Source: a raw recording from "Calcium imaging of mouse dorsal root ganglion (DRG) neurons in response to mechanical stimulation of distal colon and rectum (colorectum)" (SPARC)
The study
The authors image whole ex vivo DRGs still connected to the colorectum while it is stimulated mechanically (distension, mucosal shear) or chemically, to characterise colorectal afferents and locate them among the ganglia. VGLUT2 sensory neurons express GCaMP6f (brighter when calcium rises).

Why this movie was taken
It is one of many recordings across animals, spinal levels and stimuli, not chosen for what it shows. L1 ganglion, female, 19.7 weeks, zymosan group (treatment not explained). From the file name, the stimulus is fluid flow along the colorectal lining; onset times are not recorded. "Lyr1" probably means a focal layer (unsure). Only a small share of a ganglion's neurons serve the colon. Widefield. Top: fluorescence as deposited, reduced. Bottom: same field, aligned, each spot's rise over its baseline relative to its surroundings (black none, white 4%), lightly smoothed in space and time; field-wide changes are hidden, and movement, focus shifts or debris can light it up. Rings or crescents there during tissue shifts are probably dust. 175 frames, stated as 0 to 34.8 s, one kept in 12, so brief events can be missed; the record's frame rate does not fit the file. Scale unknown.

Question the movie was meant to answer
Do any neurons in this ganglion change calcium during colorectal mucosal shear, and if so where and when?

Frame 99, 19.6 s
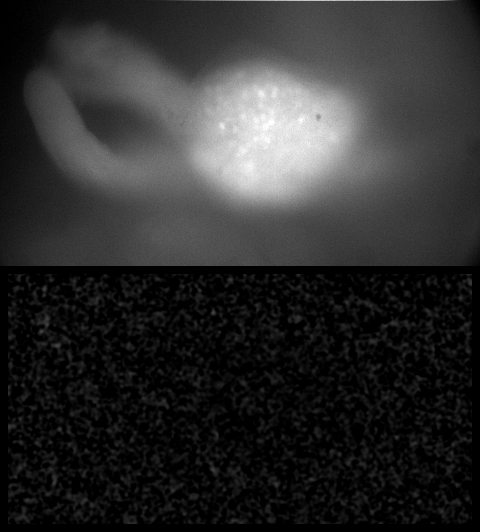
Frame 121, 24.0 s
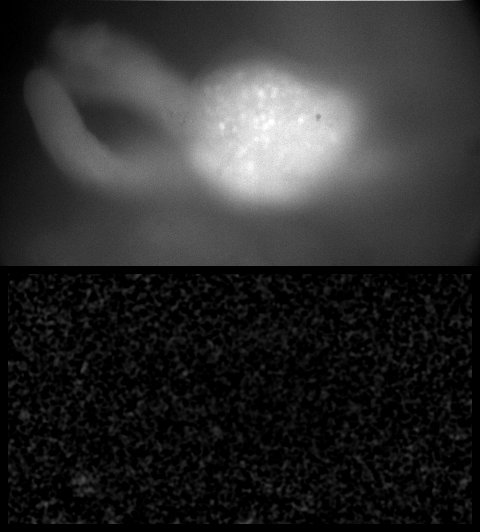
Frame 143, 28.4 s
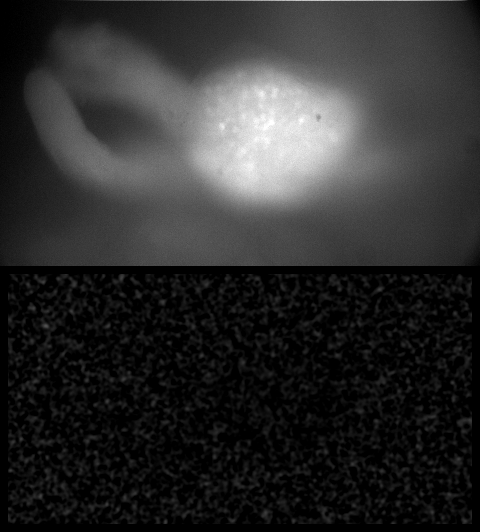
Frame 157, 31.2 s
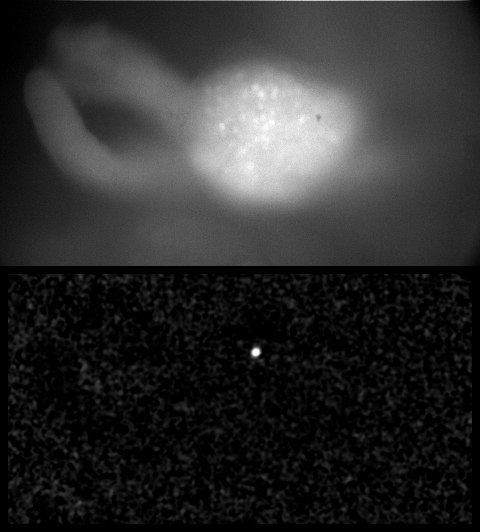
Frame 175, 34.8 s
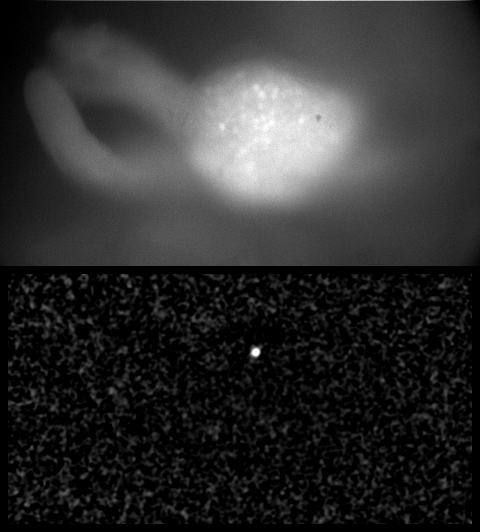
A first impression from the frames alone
A single sensory neuron switches from rest to a calcium plateau that does not decay before the recording ends. Seen: a compact spot is faint at 29.8 s, exceeds the map range at 30.8 s and keeps its place and size at 31.2, 31.8, 32.8, 33.8 and 34.8 s, with no second soma joining. My notes measured 4 to 5% above rest in the fluorescence, without decline. Established (cited in the notes): GCaMP6f in DRG somata usually recovers within 1 to 2 s of a spike. Inference: steady continued firing is likeliest, as in a slowly adapting or spontaneously active afferent. A flat top could also come from store release, impaired calcium clearance or a cell becoming damaged. The map is clipped, so it cannot separate a smooth plateau from summed spikes.

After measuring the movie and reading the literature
One nerve cell lights up late, stays lit
One sensory nerve cell in a mouse ganglion raised its calcium about 30 seconds into a colon-flow test and stayed high to the end, and the same spot did so at nearly the same moment in what appears to be a second flow test; continued firing is the likeliest cause, but nerve impulses and stimulus times were not recorded.

What causes this rise was not tested: no nerve spikes, sodium-channel block, valve times or filmed recovery exist for this file. What is seen is narrower and firm. One soma in the L1 ganglion is quiet for most of the recording, leaves rest at 29.6 s, is half-way up at 30.2 s and by about 31 s sits about 8% above rest, with no decay in the 4 s left. A scan of the whole ganglion finds no second late step, and 0 of 150 control positions match it. It is present in the raw panel, so smoothing, surround subtraction and clipping did not make it. Movement and focus did not either. Keeping one frame in 12 could hide ripple from separate spikes.

The same spot, within 0.6 pixel, steps up at 30.6 s in the other shear movie of this ganglion and also stays up: 2 of 2. The microscope can film two planes together, but these are probably separate trials: motion correlates poorly, dimming occurs in one only, and the blurred movie shows a rise near 24 s of which the sharper movie shows nothing. If so, the cell began the later trial at rest, and permanent damage is unlikely.

Continued firing is the best explanation, about 80%. The same laboratory reports a raised fluorescence baseline above 0.5 Hz and merged signals at 8 Hz with an electrode in the cell. Store release is not excluded. 'Slowly adapting' is not supported, because the flow may already have ended: pressure-following patches in this movie are active at about 6-14 and 23-27.5 s, and vibration in another animal stops near 26 s.

Whether the onset is tied to the trial is an even bet. Two random onsets fall within 0.4 s with probability 0.026, but I looked first. Against a link, the same soma also rises near 24 and 27 s in the second movie, four other sites there step at scattered times, two other animals' shear movies show no step at 29-32 s, and neither distension movie shows a sustained one; Lyr1 distension shows only a weak, brief rise at 30.4 s.

The nearest opened paper, PMC7991386, explains how firing raises the signal and describes no late onset in the text read; its traces could not be viewed. Its animals are male and this one is female. What is left as new is one cell's late onset in two trials, worth checking against the valve log, not yet a class of afferent.

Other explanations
1. Spontaneous bursting, colonic or non-colonic cell (about 50% on timing). For: extra rises of this soma and scattered onsets of 4 other sites in Lyr2. Against: 0.4 s coincidence.

2. Trial-linked through flow ending or a later event such as valve closure, refilling or contraction (about 50% on timing, off-response proper about 15%). For: pressure-following patches in this movie are active about 6-14 and 23-27.5 s, and vibration in T13 shear lasts about 4.5-26 s, so onset may follow the end of flow; weak rise at the last pressure release in Lyr1 distension. Against: no valve times; those patches show nothing clear in Lyr2 shear; the dimming at 29-34 s is absent in Lyr2.

3. Store release or slow clearance without firing (about 11%). Not tested.

4. Damage (about 4%). Against: rest at the start of all 4 movies of this ganglion, and repetition.

5. Focus, movement, debris, clipping (about 2%). Against: raw trace, 0/150 controls, <0.1 px shift, repeat at another focus.

6. Non-neuronal or neighbouring cell at the same spot (about 3%). The Lyr2 disc is blurred, so identity rests on position alone.

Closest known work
Nearest: PMC7991386 (opened), same group, preparation and sensor. Same: fluorescence baseline rises when driven above 0.5 Hz. Differs: no late-onset sustained rise described.

PMC6513768 (opened by passages): intracellular recording with GCaMP6f; at 8 Hz spikes merge into an elevated level. Differs: L5-S1 ganglia, electrical drive.

PMC11017743 (opened by passages): spontaneous firing of DRG neurons was silenced by lidocaine, revealing the true baseline calcium. Differs: in vivo, GCaMP6s, hind-paw inflammation.

PMC5298880, PMC6971316 (not opened; openings seen): gut afferent nerve recordings, leads only.

Left as new: only the late onset near 30 s, seen in 1 cell and 2 trials. Searches found no match, in titles and abstracts only.

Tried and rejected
Clipping, focus, shift and saturation as causes: rejected. Permanent damage: judged unlikely. Simultaneous-camera duplicate: judged unlikely. A general 30 s event: not found; 0 of 2 other animals. Positive control: the same step scan recovers 4 other sites in Lyr2 and 2 strong early ones in 20200611. T13 steps near 4.4 and 27 s coincide with tissue jumps and are not counted as cells. Corrected from my first draft: Lyr1 is 2.6 times, not about 4 times, as sensitive as Lyr2; trial-linked timing lowered from 60% to 50%. A plotting error cut short; that part was redone in a check. Spike counting not attempted at 5 Hz.

